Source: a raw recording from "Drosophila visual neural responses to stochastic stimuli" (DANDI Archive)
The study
The authors alter ion channel expression in single cell types of the Drosophila motion-detection circuit and ask how the timing of excitatory and inhibitory inputs relates to the speed tuning of motion detection. Mi1 neurons of the medulla are among the excitatory inputs to T4, the direction-selective cells for moving light edges.

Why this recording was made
It is one of many recordings, from control and manipulated flies, collected to measure neural responses to visual stimuli. This is a control female with no manipulation listed (Mi1_GC6f). Mi1 neurons in the optic lobe of the living fly express GCaMP6f (brighter when calcium rises), imaged by two-photon microscopy at 930 nm. One grey fluorescence panel, 0 to 59.69 s, 195 frames, each the average of 4 raw frames (2173-2952 of 11576). Times assume 13 Hz; the file also states 3 Hz, taken to be an error. Averaging blurs fast changes. Fixed contrast, light smoothing, enlarged 2x; scale not recorded; orientation may be rotated or mirrored. The stored frames appear already motion-corrected, so jumps or black margins may remain; bleaching is uncorrected. Visual stimuli were used in the session, but what was shown during this clip is not stored. Stripes or uniform flicker are probably stray stimulus light. The clip was not chosen for its content and may be uneventful.

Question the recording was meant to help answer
How does calcium in Mi1 neurons change over time during visual stimulation in a control fly?

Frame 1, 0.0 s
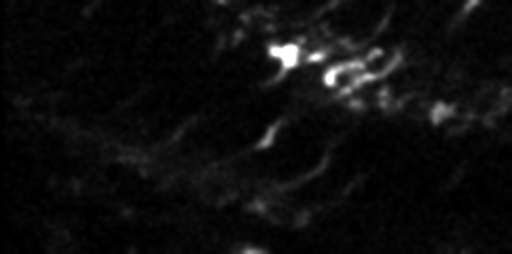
Mi1 neurons carry brightness-increase signals through the fly's medulla, roughly one per visual column, so each samples one point in space. From other work, light hyperpolarizes the photoreceptor target L1, which cuts its inhibitory glutamate release; Mi1 is relieved, depolarizes and its calcium rises, although this ON response also depends on GABAergic inhibition and is not the work of one synapse (PMC6845231). Its axon crosses the medulla, with arbors in layers M1, M5 and M9/10, and releases acetylcholine onto T4 dendrites in M10. T4 compares this input with differently timed neighbours to compute direction, so the time course of Mi1 calcium matters for speed tuning. This control fly provides the unmanipulated reference.

Here the plane cuts the Mi1 array obliquely. Knotted, curled processes and swellings form one band, probably a layer of arbors, while thin neurites run between it and a fainter, more diffuse band that is probably another layer; I cannot assign layer numbers. GCaMP6f is very uneven: one compact swelling saturates, the tip of a hooked arbor nearby does too, and a spot beyond the second band is moderately bright, while most processes are dim. That could mean higher calcium in those cells, but expression level or how well each process lies in focus could equally explain it. A single frame gives no baseline, so whether any Mi1 is responding must come from changes over time.

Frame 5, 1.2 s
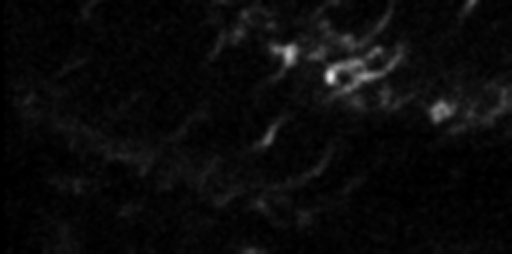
Calcium in many Mi1 processes is probably falling, as expected if these neurons are leaving an earlier excited state. GCaMP6f in the saturated swelling declines steadily over about a second to well under half; the small bouton-like spot beside it falls by a similar fraction, fastest at the start, whereas clipping hides how far the swelling fell at first. The hooked arbor dims much less. The separate swelling farther along the same band instead nearly doubles by 0.6 s, as the second-band spots rise with it, and then both fall below half of that peak by 1.2 s. Mi1 cells viewing different points could fall out of step like this. With less drive, calcium channels would close while pumps and buffers clear the ion, and GCaMP6f unbinding adds a tail.

A small focus shift is a serious alternative for the shared fall after 0.6 s: by 1.2 s some fine neurites near the arbor band look clearer or longer while their neighbours dim. Without the stimulus record, I cannot call this a response to darkening.

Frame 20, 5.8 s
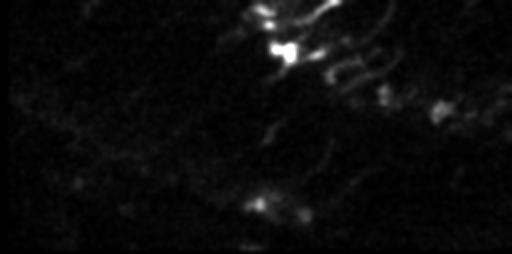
A group of Mi1 processes at the near edge of the band is excited twice, and the second time its neighbours follow, probably because nearby columns received fresh excitatory drive one after another. The edge bulbs and their neurite brighten strongly at 2.2–2.5 s, fade, and are strong again by 4.9–5.2 s, while the swelling that started out saturated is still low. GCaMP6f in that swelling then climbs from low to saturation between 5.2 and 5.8 s, together with the bouton beside it. This lead of about a third of a second or more makes the edge group probably a different cell. Two spots in the second band begin to rise at 5.2 s and are bright by 5.8 s; these may be deeper arbors of some of these cells, depolarized through their axons, though I cannot trace a connection.

The hooked arbor fades overall from 2.8 s, and the far swelling, strong at 4.3–4.9 s, dims as the group rises. Such opposite changes, with shapes and positions preserved, weaken the focus-shift explanation for the earlier decline, which was more likely the end of a similar event. Column-by-column light changes would fit, but spontaneous activity remains possible. The array as a whole is dim from 3.1 to about 4 s, yet the far swelling brightens within that time, so weak drive to most cells fits better than lost focus.

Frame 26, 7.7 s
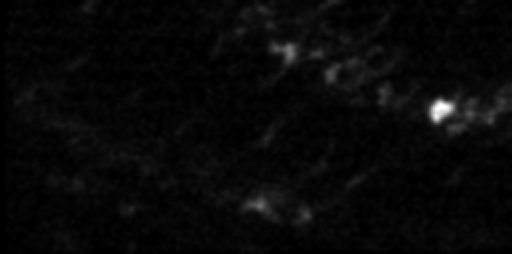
The Mi1 calcium event in the earlier group ends, and a separate one starts farther along the arbor band. GCaMP6f in the saturated swelling, its bouton and the neighbouring bulbs and neurite falls steeply from 5.8 to 6.5 s, then levels off near 7.1 s. A fast fall that slows this way suggests excitation stopped while pumps and buffers cleared calcium, with indicator unbinding adding to the tail.

The far swelling stays low until 6.5 s, rises partway at 6.8 s, dips, then climbs to saturation by 7.7 s as small processes beyond it brighten. Its fixed shape and the fading of the first group argue against a whole-field light or focus change. Mi1 columns sampling different points of a changing scene would probably alternate like this, but spontaneous activity could too.

The two second-band spots dim early but then hold, keeping more of their signal than the group. If they belong to the same cells, their calcium clears differently; they may instead belong to other Mi1 cells.

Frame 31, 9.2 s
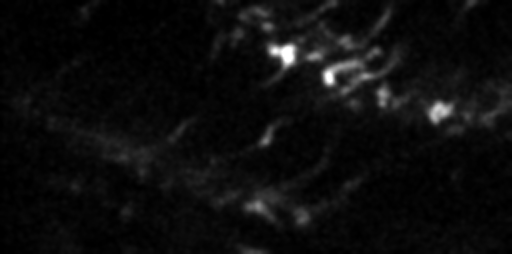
Calcium now rises across many Mi1 processes at once, probably because a wider patch of columns is receiving excitatory drive. From 8.6 to 8.9 s GCaMP6f increases in the original swelling and its bouton, in neurites crossing between the bands, and in the diffuse second band. By 9.2 s the swelling saturates and the hooked arbor, which lagged, jumps to saturation too, while the second band gains little more. These two faded and rose in opposition earlier, so they probably belong to separately driven cells that now share an input, as a larger bright region would provide.

The far swelling does not join: its calcium stays below the 7.7 s peak, which argues against a uniform light change. A focus shift could still contribute, since fine neurites sharpen and a spot appears at the field edge. The near-field-wide dip at 8.0 s, partly reversed by 8.3 s, is probably movement.

The two second-band spots rise again with the swelling, consistent with shared cells but not proof.

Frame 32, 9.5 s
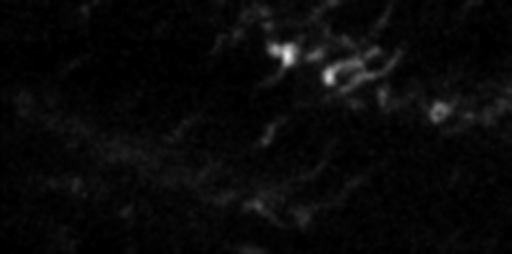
Calcium may be starting to fall in many Mi1 processes, but most of this sudden dimming probably comes from the brain moving slightly through the focal plane. Within about 0.3 s, GCaMP6f drops in every main structure, even though they did not follow a common time course earlier: by about a third in the original swelling, its bouton and the hooked arbor, and by about half in the far swelling, the small cluster between it and the hook, and both second-band spots. Their outlines change too: the far swelling goes from a lobed clump to a ring with a dim centre, and the small cluster narrows, while the thin neurite leaving the hook stays clear. Calcium clearance alone should dim a process without reshaping it, although a fading swelling could also reveal structure that brightness had hidden. The ring is probably a curled process, or a swelling whose centre excludes cytosolic indicator.

No cell is spared, and clipping of the swelling and hook one step earlier means their true falls could be larger. This makes the shared drive I proposed at 9.2 s less certain, because focus may also have contributed to that rise.

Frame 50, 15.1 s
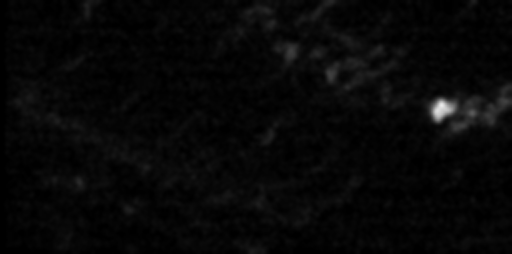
Calcium activity passes along the arbor band from one group of Mi1 processes to the next, as separately driven columns would show. As GCaMP6f in the original swelling falls by 10.5 s, the hooked arbor brightens along its length and saturates at its tip. It stays strong, with a modest dip near 11 s, until 13.2 s, so its cell probably receives sustained or repeated excitation. It then fades steeply: its outline is intact but much dimmer at 14.2 s, as expected if calcium channels close and pumps clear the ion. At 14.5 s all these cells are low; the far swelling then jumps about threefold in one step and nears saturation by 15.1 s as processes beyond it brighten, so general dimming cannot explain the handover, though focus may add to the hook's loss.

The far swelling's return to a lobed clump at 10.5 s is compatible with movement at 9.5 s. The second-band spots brighten at 10.5 s as the original swelling falls, brighten again at 11.7 s, and fade after 12 s while the hook stays high. This weakens my shared-cell idea; they follow the short neurite segment between the bands almost step for step here. Without the stimulus record, spontaneous activity remains possible.

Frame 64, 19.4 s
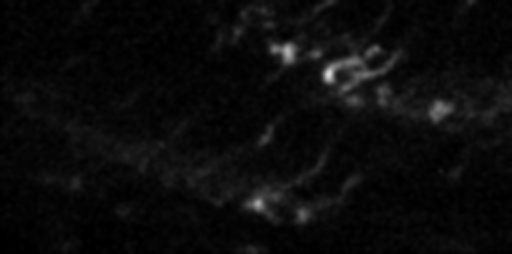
Mi1 excitation moves to different columns, then spreads over a wider patch. As the far swelling fades after 15.1 s, most of the arbor band brightens together for one step at 16.3 s, and then the cells part: GCaMP6f is strong by 16.6 s in the bulbs and neurite at the field edge beside the original swelling, and in the small cluster between hook and far swelling. The original swelling joins at 16.9 s. The cluster has faded by 17.2 s while the edge group stays strong, falling only later. By 18.5–18.8 s the edge group is dim, but calcium has risen in the original swelling, hook and far swelling. This exchange fits separate columnar drive better than a whole-field change, though spontaneous activity remains possible. The edge group and the original swelling again run on different time courses, so they probably belong to different cells.

From 18.8 to 19.4 s the hook and second-band spots strengthen while the original swelling does not. Neurites rising from the spots toward the first band also brighten, probably axons carrying depolarization between layers. The spots more than triple between 15.7 and 16.3 s while the short neurite segment barely changes, weakening the link I suggested at 15.1 s.

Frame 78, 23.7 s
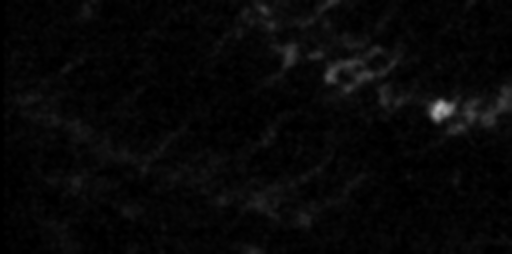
Much of the Mi1 array brightens together in a brief burst, after which the far cell alone stays strongly excited. GCaMP6f in the hook and second-band spots drops by half by 20.0 s, while the far swelling holds its signal and then sinks. At 21.8 s the far swelling jumps to saturation, and the hook, small cluster, original swelling and spots all rise in the same step, although the edge bulbs do not. A broad patch of drive could do this, but the brain also moves here: the hook's outline is blurred at 21.2–21.8 s and sharpens by 22.2 s, so focus probably contributes. The far swelling remains bright after the outlines recover, which supports a real calcium rise in that cell.

The hook and original swelling have faded by 22.8 s. At 23.1 s the far swelling peaks a second time together with the small cluster and the spots, which suggests shared or overlapping input without a clear delay between those columns. By 23.7 s the cluster has nearly faded and the far swelling is still strong, so its drive probably lasts longer. The spots light at 23.1 s while the short neurite segment stays dim, further weakening that link. Spontaneous activity remains possible.

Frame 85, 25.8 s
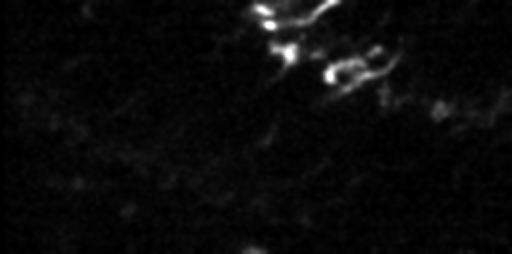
Excitation now returns to the near part of the Mi1 arbor band as the far end switches off, continuing the exchange between separately driven columns. GCaMP6f in the far swelling holds until 24.0 s, falls steeply by 24.6 s and stays low, probably as its drive ends and calcium is cleared. The edge bulbs and neurite begin to rise at 24.6 s and are strong by 25.2 s, when the hook is climbing too. The original swelling, which lies between them, lags, rising mainly from 25.2 to 25.8 s. That order does not fit one light feature sweeping steadily along the band; different input strengths, a more complex pattern or spontaneous activity could produce it.

The bouton roughly doubles in step with its swelling, though it stays much fainter, so the two can still be one cell. The second-band spots fade and stay dim while the hook nears saturation, which weakens their link, although the diffuse band's dimming may partly be focus. A separate spot beyond that band brightens mainly from 25.2 s, alongside the late-rising swelling rather than with the start of the edge group, so it may be a deeper arbor of the swelling's cell, or of a cell sharing its input.

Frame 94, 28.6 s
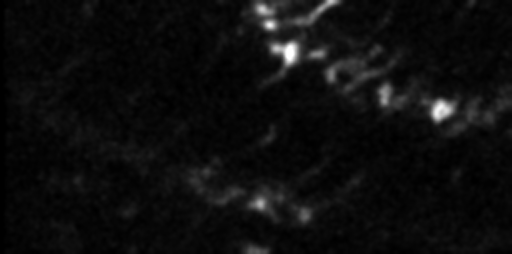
Excitation first builds in the near part of the Mi1 arbor band, then returns to the far part. The original swelling, late to rise, saturates with its bouton, both peaking near 27 s; they stay strong through 27.7 s and then weaken. This shared course supports one cell. The neurite leaving the swelling toward the second band also brightens, probably as depolarization enters the axon. The deeper spot beyond the second band reaches a strong peak at 26.5 s as the swelling saturates, which fits a deep arbor of that cell; its dip at 26.8–27.1 s is at least partly a small shift carrying it off the field edge.

The hook holds near saturation until 26.8 s, then fades over about a second and a half while the swelling stays high, so their drives probably end separately. GCaMP6f in the far swelling dips, recovers at 28.3 s and nears saturation at 28.6 s.

The small cluster and second-band spots jump mainly in that last step, while the hook is dim, further weakening the hook–spot link. The band's abrupt return could be new deep-arbor calcium, but some blurring of the hook leaves focus movement possible.

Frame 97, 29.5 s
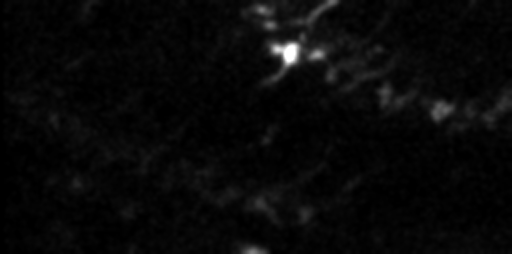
The original Mi1 swelling stays excited while the far end of the arbor band and the second band switch off, another exchange that separate columnar drive explains well. Calcium in the far swelling and small cluster peaks together at 28.9 s, then falls steeply, with most of their GCaMP6f signal gone by 29.5 s. That speed suggests their drive stopped abruptly and calcium was cleared quickly. Over the same period the original swelling saturates, and its bouton and the neurite leaving it brighten and stay strong, which further supports one cell with depolarization entering its axon.

The edge bulbs and second-band spots fade too, so a small focus shift may add to the loss, although the far swelling keeps its outline as it dims. The spots rise and fall with the far group this time, perhaps through a shared input. The deeper spot beyond that band stays about level while the edge group loses half its signal, which favours the original swelling's cell as its source over the edge group.

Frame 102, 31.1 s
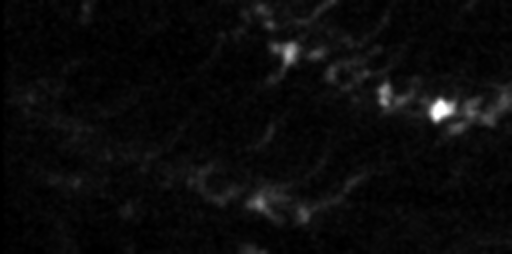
The far Mi1 group is re-excited about two seconds after its last peak, while the original swelling switches off, again fitting separate columnar drive. Calcium in the original swelling and its bouton falls through 30.5 s, and the neurite leaving it dims too, probably as channels close and calcium is cleared through the cell; all three partly recover at 30.8 s. The far swelling stays low until 30.5 s, rises at 30.8 s and saturates by 31.1 s. The handover therefore has a short, weakly active gap rather than a strict see-saw, which argues against direct mutual suppression. Spontaneous activity remains possible.

The processes beyond the far swelling brighten with it; the small cluster rises mainly in the last step. The second-band spots and the neurite rising from them join this rise, as the spots did at 28.6 s, strengthening the case for a shared input, though small focus shifts may contribute. The deeper spot fades alongside the original swelling, so it may be that cell's deep arbor instead of the edge group's.

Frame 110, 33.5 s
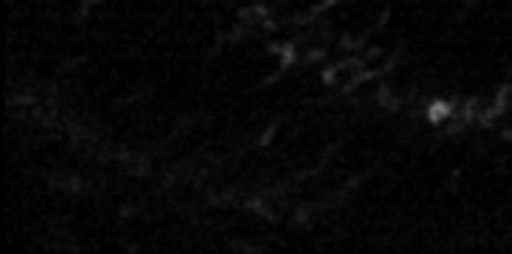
Calcium declines across the Mi1 array without another group taking over, so most columns probably now receive weak drive. The small cluster loses most of its GCaMP6f signal by 32.0 s and the second-band spots fade in steps, almost vanishing by 33.2 s. The far swelling first halves by 31.7 s, nearly as abruptly as after 28.9 s, but rebounds almost to its peak at 32.3 s and only then declines slowly to less than half by 33.5 s. Its excitation was therefore probably renewed and then weakened gradually; the whole two seconds is not one slow clearance.

The short neurite segment between the bands persists faintly, and the hook brightens slightly at 33.2 s before weakening, which argues against uniform dimming. The original swelling also fades to a low level, so reduced drive here did not require a rival group to switch on. This again argues against a strict see-saw.

As the far swelling dims, its centre emerges darker within nearly the same outline; the ring at 9.5 s was therefore weaker evidence for movement than I suggested. Some focus loss remains possible, especially in the second band.

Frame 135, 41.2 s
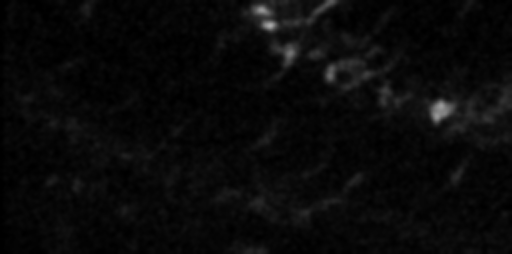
The quiet period ends, and Mi1 cells along the arbor band are excited again in short, separate events, as independently driven columns would be. The far swelling, dim by 34 s, is bright from 34.8 s and saturates, and the small cluster joins as it fades, by 36.0–36.3 s. By 37.5 s both are nearly dark while GCaMP6f brightens strongly along the whole hook, suggesting that depolarization spreads throughout one cell's arbor. The hook has faded again by 38.8 s, as expected if its drive was brief and calcium was then cleared.

The far swelling and cluster then rise together, peaking at 39.7 s. The original swelling climbs as they fall and stays saturated to 40.6 s, its bouton following, while the edge bulbs stay dark. The deeper spot beyond the second band brightens with the swelling at 40.3 s, so it probably belongs to that cell and not to the edge group. By 41.2 s this reverses: the edge bulbs and their neurite are strong, the swelling has faded and the deeper spot is dim.

The second-band spots stay dim during the hook's event, again weakening that link. They rise with the cluster and far swelling at 39.4–39.7 s, but not at 36.0 s, so shared input is inconsistent. Spontaneous activity remains possible.

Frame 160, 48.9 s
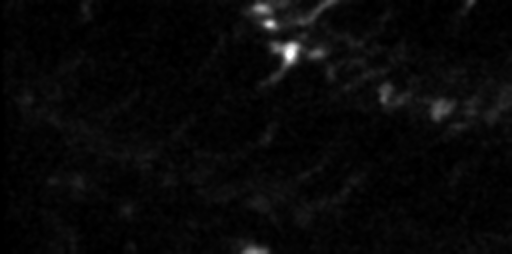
The Mi1 array passes through another quiet gap and is then re-excited at the near end of the arbor band. At 42.2 s the edge bulbs are strong while the far swelling, small cluster and second-band spots rise together. The far swelling dips and then saturates again at 43.1–43.7 s with the processes beyond it, and the hook brightens, while the edge group becomes nearly dark. The small cluster does not repeat with that second far peak, so the two probably belong to different cells despite their shared events; the spots stay dim as well. By 46.5 s calcium is low everywhere, yet the original swelling and its thin neurite remain faintly outlined, which favours weak drive over lost focus.

At 47.7 s GCaMP6f saturates in the original swelling, with its bouton and neurite brightening, and the deeper spot beyond the second band lights up too. Both swelling and spot weaken by 48.9 s as the edge bulbs return. The spot was also faint during the earlier edge-group event, strengthening the idea that it is the swelling cell's deep arbor, reached by depolarization along the axon. I cannot trace that axon continuously, and shared input or spontaneous activity remains possible.

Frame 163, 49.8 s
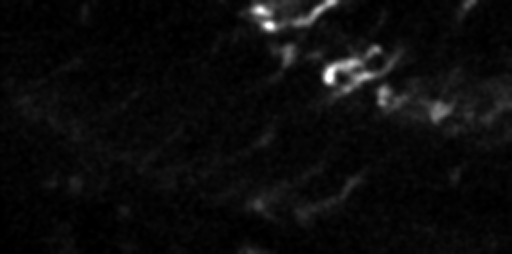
The Mi1 cell with the hooked arbor enters a strong excited state as the original swelling's cell switches off, again fitting separate columnar drive. GCaMP6f in the hook rises from barely visible at 48.9 s to saturation in its curled end by 49.8 s, with both strands and the thin neurite leaving them brightening together. This probably reflects depolarization opening calcium channels throughout one cell's arbor. The original swelling declines steadily over the same second, as expected when drive stops and calcium is cleared. The deeper spot fades on the same course while the edge bulbs and their neurite strengthen, further supporting it as the swelling cell's deep arbor.

The small cluster and far swelling roughly double by 49.5 s. The second-band spots and rising neurite brighten with them at 49.2 s, when the hook is only starting. The spots then plateau as the hook climbs, so they follow the cluster and far swelling more closely than the hook here, although the neurite strengthens slightly. Spontaneous activity remains possible, but these opposite changes argue against a whole-field focus shift.

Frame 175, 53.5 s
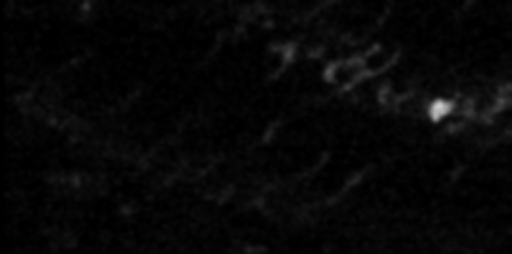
The hooked cell stays excited for about three seconds and then switches off, leaving the far Mi1 group the most active, as happened near 15 s. GCaMP6f in the hook reaches its plateau near 50.2 s and remains strong through 52.3 s, so its drive is probably sustained or renewed. Both strands then fade together over about a second, as expected if calcium channels close and pumps clear the ion throughout one arbor. The edge bulbs and their neurite had already collapsed between 50.5 and 51.1 s, so these neighbours are probably driven separately.

Calcium in the far swelling stays moderate until 52.9 s, then rises by about half by 53.2–53.5 s, while the processes beyond it gain little. The small cluster stays dim, further separating it from the far cell. The hook's intact outline and the far swelling's rise make focus loss unlikely. The second-band spots fade slightly by 51.7 s while the hook is strong and partly recover at 52.0–52.3 s, when the far swelling is a little brighter, so they again do not follow the hook. Spontaneous activity remains possible.

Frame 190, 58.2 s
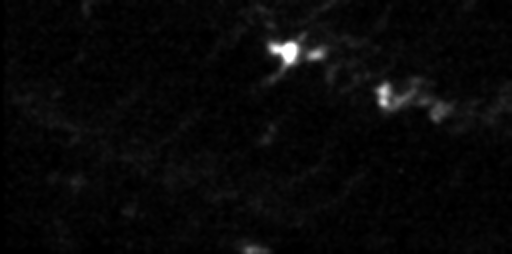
Two separate Mi1 cells become strongly excited together after a quiet gap, while the hooked cell between them stays silent. Activity first runs down unevenly: the far swelling loses much of its signal by 54.2 s, jumps back to at least its earlier level for one step at 54.8 s, then fades within about half a second, as a brief renewed drive would produce. The original swelling rises only modestly through 56.0 s, briefly joined by the edge bulbs, and by 57.2 s calcium is low everywhere. Within the next second GCaMP6f saturates in the original swelling, its bouton and neurite brighten, and the small cluster lights up along its curved process.

Drive that skips a neighbour fits a patchy pattern across columns better than one continuous patch of light or a focus shift, though spontaneous activity remains possible. The far swelling gains little, further separating it from the cluster. The deeper spot brightens with the original swelling while the edge bulbs stay dim, again supporting it as that cell's deep arbor. The second-band spots do not follow the cluster, so the shared input I proposed at 31.1 s looks weaker still.

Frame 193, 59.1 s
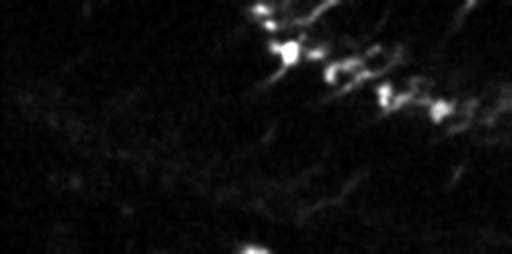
Excitation spreads along the Mi1 arbor band until cells that usually alternated are active together, probably because a wider patch of columns now receives drive. The original swelling and small cluster stay bright while the others join in steps. The edge bulbs and their neurite rise faintly by 58.5 s and strongly by 58.8 s. The hook rises a little by 58.5 s, stalls, then brightens along both strands by 59.1 s, as the far swelling jumps too. This overlap is further evidence against mutual suppression. The 58.2 s pattern may therefore have been a staggered onset rather than drive that skipped the hook.

Thin neurites between the bands also brighten, possibly axons carrying depolarization deeper, though sharper focus could contribute. The second-band spots stay dim, so any such signal does not visibly reach them. The deeper spot nears saturation as the edge bulbs rise; because the original swelling is clipped, this cannot show which cell owns it. Spontaneous activity remains possible.

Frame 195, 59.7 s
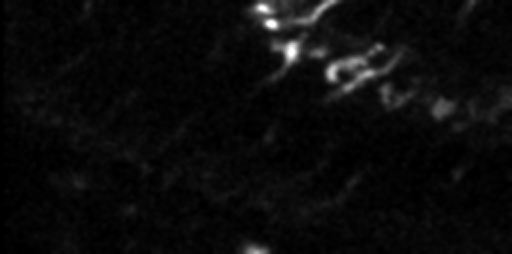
The shared excitation breaks up within about half a second, because the Mi1 cells that overlapped at 59.1 s switch off at different times. Calcium in the small cluster and far swelling falls first, with a large GCaMP6f drop by 59.4 s and further dimming by 59.7 s. Their drive probably ended abruptly and calcium was then cleared. The original swelling is still clipped at 59.4 s, then fades with its bouton. The hook brightens along both strands by 59.4 s and stays strong despite slight weakening, while the edge bulbs hold and their neurite brightens. These differences fit separately timed columnar inputs, although sharper strands allow a small focus contribution.

The deeper spot dims as the edge group stays strong, which again favours it as the original swelling cell's deep arbor.

Over this clip, Mi1 calcium rises and falls in repeated events, from single steps of about 0.3 s to roughly four and a half seconds, sometimes overlapping between cells. Without the stimulus record, visual drive cannot be separated from spontaneous activity.

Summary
Mi1 neurons carry brightness-increase signals through the medulla, roughly one per visual column. From other work, light relieves L1's glutamatergic inhibition, with GABAergic inhibition also shaping the response (PMC6845231), so Mi1 depolarizes, calcium enters and acetylcholine is released onto T4. GCaMP6f reports this calcium with some delay.

Calcium rose and fell repeatedly in what are probably several Mi1 cells along one arbor band. The original swelling peaked near 5.8 s as the far swelling dimmed, and the far swelling took over by 7.7 s. Activity passed from the hooked arbor to the far swelling by 15.1 s and again by 53.5 s, but at 21.8 s the two brightened together. The far swelling collapsed after 28.9 s and saturated again by 31.1 s. Activity was low near 34, 46.5 and 57.2 s. Most groups overlapped at 59.1 s, then switched off at different times by 59.7 s. Separately driven columns explain this best. Focus movement may have contributed, especially at 9.5 and 21.8 s.

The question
The movie answers this partly. Mi1 calcium changes in repeated local events, lasting from about 0.3 to 4.5 s. Parts of one presumed cell move together: the original swelling and its bouton correlate at 0.97, and the hook's tip and strands at 0.98. Different cells are much less alike: edge group and swelling 0.43, swelling and hook 0.22, swelling and far swelling −0.11. No pair of cells with a sizeable correlation shows a consistent delay. Neighbours can alternate (49.2–49.8 s), be quiet together (57.2 s) or overlap (59.1 s), so the array does not act as one unit here. In another control fly's clip the sampled processes rose and fell together (median correlation 0.92), so asynchrony is not a fixed property of Mi1 recordings; different stimuli could explain the contrast, but neither clip stores one.

Without the stimulus record, I cannot tell visual responses from spontaneous activity or measure latency and speed tuning. Clipping hides peak heights, averaging blurs onsets, and this clip alone permits no comparison with manipulated flies.

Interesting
1. The far swelling's calcium falls at different speeds. It lost about two thirds of its signal within 0.6 s after 28.9 s and half within 0.6 s after 31.1 s, but after the rebound at 32.3 s it took over a second to halve. Abrupt versus gradual loss of drive could explain this. Confidence is moderate, because clipping and focus interfere. Repeated light steps and ramps, imaged unclipped with simultaneous voltage imaging, would test it.

2. The deeper spot may be the deep arbor of the original swelling's cell. It correlates with the swelling at 0.75 against 0.41 for the edge group, and rises with the swelling at 26.5, 40.3, 47.7 and 58.2 s. At 5.8 s, however, it is dim while the swelling saturates, and it lies at the field edge where small shifts cut it off. Confidence is moderate. Single-cell labelling with volumetric imaging would test it.

3. The second band loses its signal in stages. The short neurite segment no longer shows clear events after about 22 s, while the second-band spots peak at 28.9 s and then reach progressively lower maxima, with almost no response at 59.1 s. The first band still saturates and the deeper spot gets brighter late in the clip, so a slow focus drift is more likely than bleaching; layer-specific calcium regulation or different inputs are also possible. Confidence is low. A calcium-insensitive co-label imaged in both layers would separate these.

